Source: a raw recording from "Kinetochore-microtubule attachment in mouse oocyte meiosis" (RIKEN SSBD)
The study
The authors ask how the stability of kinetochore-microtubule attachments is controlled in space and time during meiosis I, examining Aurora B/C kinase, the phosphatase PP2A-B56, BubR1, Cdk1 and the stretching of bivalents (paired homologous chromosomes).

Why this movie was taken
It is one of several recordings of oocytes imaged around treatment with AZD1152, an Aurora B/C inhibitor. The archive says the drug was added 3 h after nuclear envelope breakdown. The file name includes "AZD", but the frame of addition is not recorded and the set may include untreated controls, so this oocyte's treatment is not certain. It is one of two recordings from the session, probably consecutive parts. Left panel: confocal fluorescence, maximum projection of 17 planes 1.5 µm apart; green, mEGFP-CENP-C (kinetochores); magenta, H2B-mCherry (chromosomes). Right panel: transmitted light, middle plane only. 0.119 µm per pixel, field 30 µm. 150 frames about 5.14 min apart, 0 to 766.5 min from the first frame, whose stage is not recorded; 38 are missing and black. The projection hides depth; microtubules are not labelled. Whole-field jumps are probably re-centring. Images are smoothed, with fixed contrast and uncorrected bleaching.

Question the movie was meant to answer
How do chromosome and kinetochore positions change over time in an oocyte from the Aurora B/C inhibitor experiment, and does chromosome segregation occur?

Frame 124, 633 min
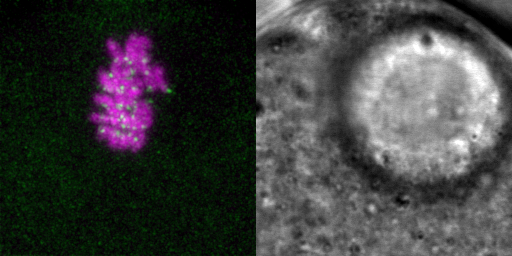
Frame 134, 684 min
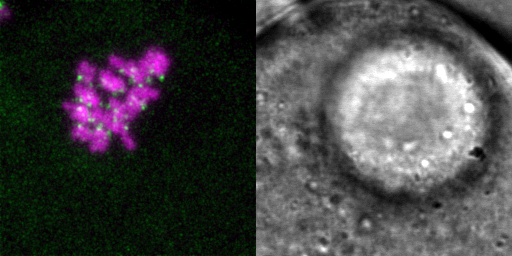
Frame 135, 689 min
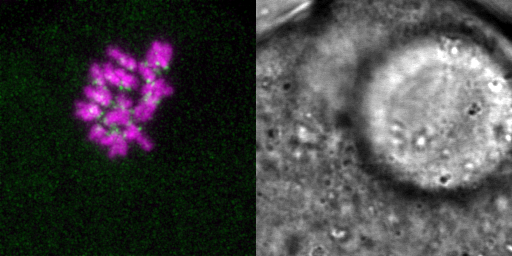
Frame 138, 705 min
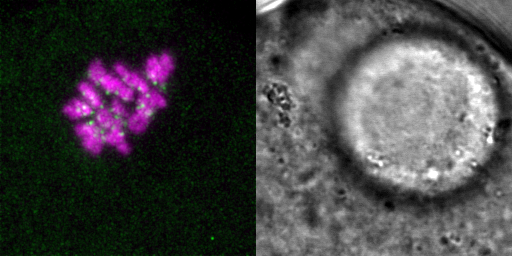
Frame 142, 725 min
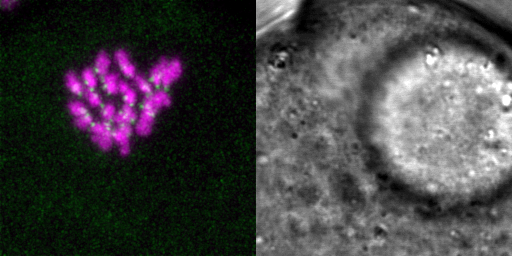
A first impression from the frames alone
The plate turns from edge-on to face-on while nearby landmarks barely change. Seen: the array is a band through 612-633 min, opens from about 669 min and is a rosette with a central space by 705-720 min. Over the same period the cortex stays on the same side and the sphere's projected offset changes only a few micrometres. The sphere is at its closest projected approach, about 5 µm, as the turn begins. If the whole oocyte rolled this far, a bulky landmark beside the plate would usually sweep farther across the view. Inference: the metaphase II spindle may have rotated within the cytoplasm, possibly tipped by the sphere. A whole-cell turn could still leave a similar offset by coincidence of depth.

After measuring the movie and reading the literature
Egg's chromosome plate turns towards the viewer
Late in this one recording, the chromosomes kept in a mouse egg, first seen as a bar, slowly turn until they are seen as a ring, but the film cannot tell whether only the spindle turned or the whole egg rolled.

The test that would settle the cause, a depth-resolved fit or a spindle label, cannot be run on this projection. What follows is one turn in 1 of 1 oocyte; none of the three other movies reaches this stage.

After the polar body forms, the chromosomes left in the oocyte make a compact plate near the cortex. For about 200 min it is seen nearly edge-on. It opened briefly in 5 of 36 frames and closed each time. From about 633 to 720 min it opens into a rosette and stays open: short/long ratio 0.51±0.07 before, 0.75 after. The long axis stays near 14 µm while the short one grows from 6.9 to 10.8 µm, as expected of a tilting disc and not of one spreading in all directions. As a disc, it turns by 55-66°, or 71-90° for the other unseen sign of tilt. The smooth zone beside it in transmitted light moves from left to upper left, so the spindle probably turned with the chromosomes. The first reader's description holds, though the end view is oblique.

Why it turned is open. Cortex, sphere and polar body barely move in the image, which suggests a spindle turning in a still cell. But a round cell rolling about the line through plate and centre keeps its outline, and the sphere lies largely above or below the plate. One rigid rotation leaves errors of 13-16° if the sphere's distance is fixed. It fits to 4-10° only if that distance changes, which is no longer strictly rigid. The test is weak in both directions: 5 of 8 random large turns fitted within 16° with free distances, 2 of 8 with fixed ones. I hold the two causes equally likely.

The sphere as a cause has little support. It moved from 13.7 to 7.5 µm while the plate stayed edge-on, had been nearly as close earlier, and moved away as the turn went on. It is probably injection oil (general knowledge).

Nearest paper opened: PMC8448345, where mouse meiosis II spindles rotate after activation. What differs is the absence of anaphase here. The record and abstract do not mention the turn; the full paper was not reachable.

Could processing have made it? Projection hides the sign of tilt and all depths, so it limits the cause and could make overlap look like closeness. It does not by itself make a bar widen over 20 valid frames. There is no time averaging. Four thresholds agree, brightness drifts without a step at the turn, and missing frames leave gaps but not a trend. The excerpt ends at frame 150, so whether the plate turns back is unseen.

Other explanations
1. Spindle turns within a still oocyte (0.45 in all). For: cortex, sphere and polar-body directions hardly move in the image; strict rigid fits leave 13-16°. Against: landmark and tilt errors may be nearly that large; sphere and probably cell centre lie steeply in depth from the plate, where directions are poorly known.
2. Whole oocyte rolls (0.45). For: a round cell rolling about the line through plate and centre keeps its outline; the relaxed fit is good. Against: the strict fit is poor, and the relaxed one lets the sphere move.
3. The sphere tips the spindle (about 0.05, part of rival 1). For: its projected offset is smallest as the turn starts. Against: it was nearly as close earlier (7.7 µm at frame 80, 8.6 at 88) with no lasting turn; its offset fell from 13.7 to 7.5 µm between 90-103 and 117-122 while the plate stayed edge-on; it grew again during the turn. Contact cannot be judged in a projection.
4. Loosening with no change of normal (0.1). Against: long axis unchanged; smooth zone changes side. For: a stray chromosome at the upper right in 134-142 and separated arms late on show some internal rearrangement.
5. Artefact (below 0.02). See the last paragraph of the full report.
6. A mobile drop: the sphere is probably injection oil (general knowledge; Methods not seen) and moves relative to the plate, so it is a poor rigid landmark for either side.

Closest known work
PMC8448345 (opened, passages) is nearest: mouse metaphase II spindles are held parallel to the cortex and rotate after activation, by about 50° in controls; in 10 of 35 PLK1-inhibited oocytes the spindle spun around the cell periphery. Same: a mouse meiosis II spindle changing orientation by tens of degrees within about 2 h. Different: theirs follows anaphase onset and is measured in 3D; here there is no anaphase and no depth.
PMC6680117 (opened, passages): 3D chromosome tracking in meiosis II relative to spindle axis and equator. The passages read do not report whole-plate turns.
PMC3179692 (abstract only): chromosome-induced polar-body extrusion; a different event.
Left as new: at most one turn without anaphase, with the cause unknown. No paper found on an injected drop turning a spindle.

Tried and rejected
Green haze as a cortex tracker: its direction moved from about 106 to 139°, which alone would suggest a cell turn, but it is a maximum projection and the sphere displaces the haze, and the hand-read cortex did not move. Rigid fits: strict 13-16°, relaxed 4-10°; the random-direction control shows they cannot discriminate. A first run of that control returned no output and was repeated smaller (25 directions, 8 of them turns above 40°). Kinetochore-spot axes: short axis 7.1 to 8.8 µm and spots 24 to 31, in line with opening, but the long axis was 10.6-11.0 µm in 80-114 and 11.8-14.4 after, too noisy to support a constant diameter. Granule motion was not attempted. Reading 5 µm as contact: rejected.

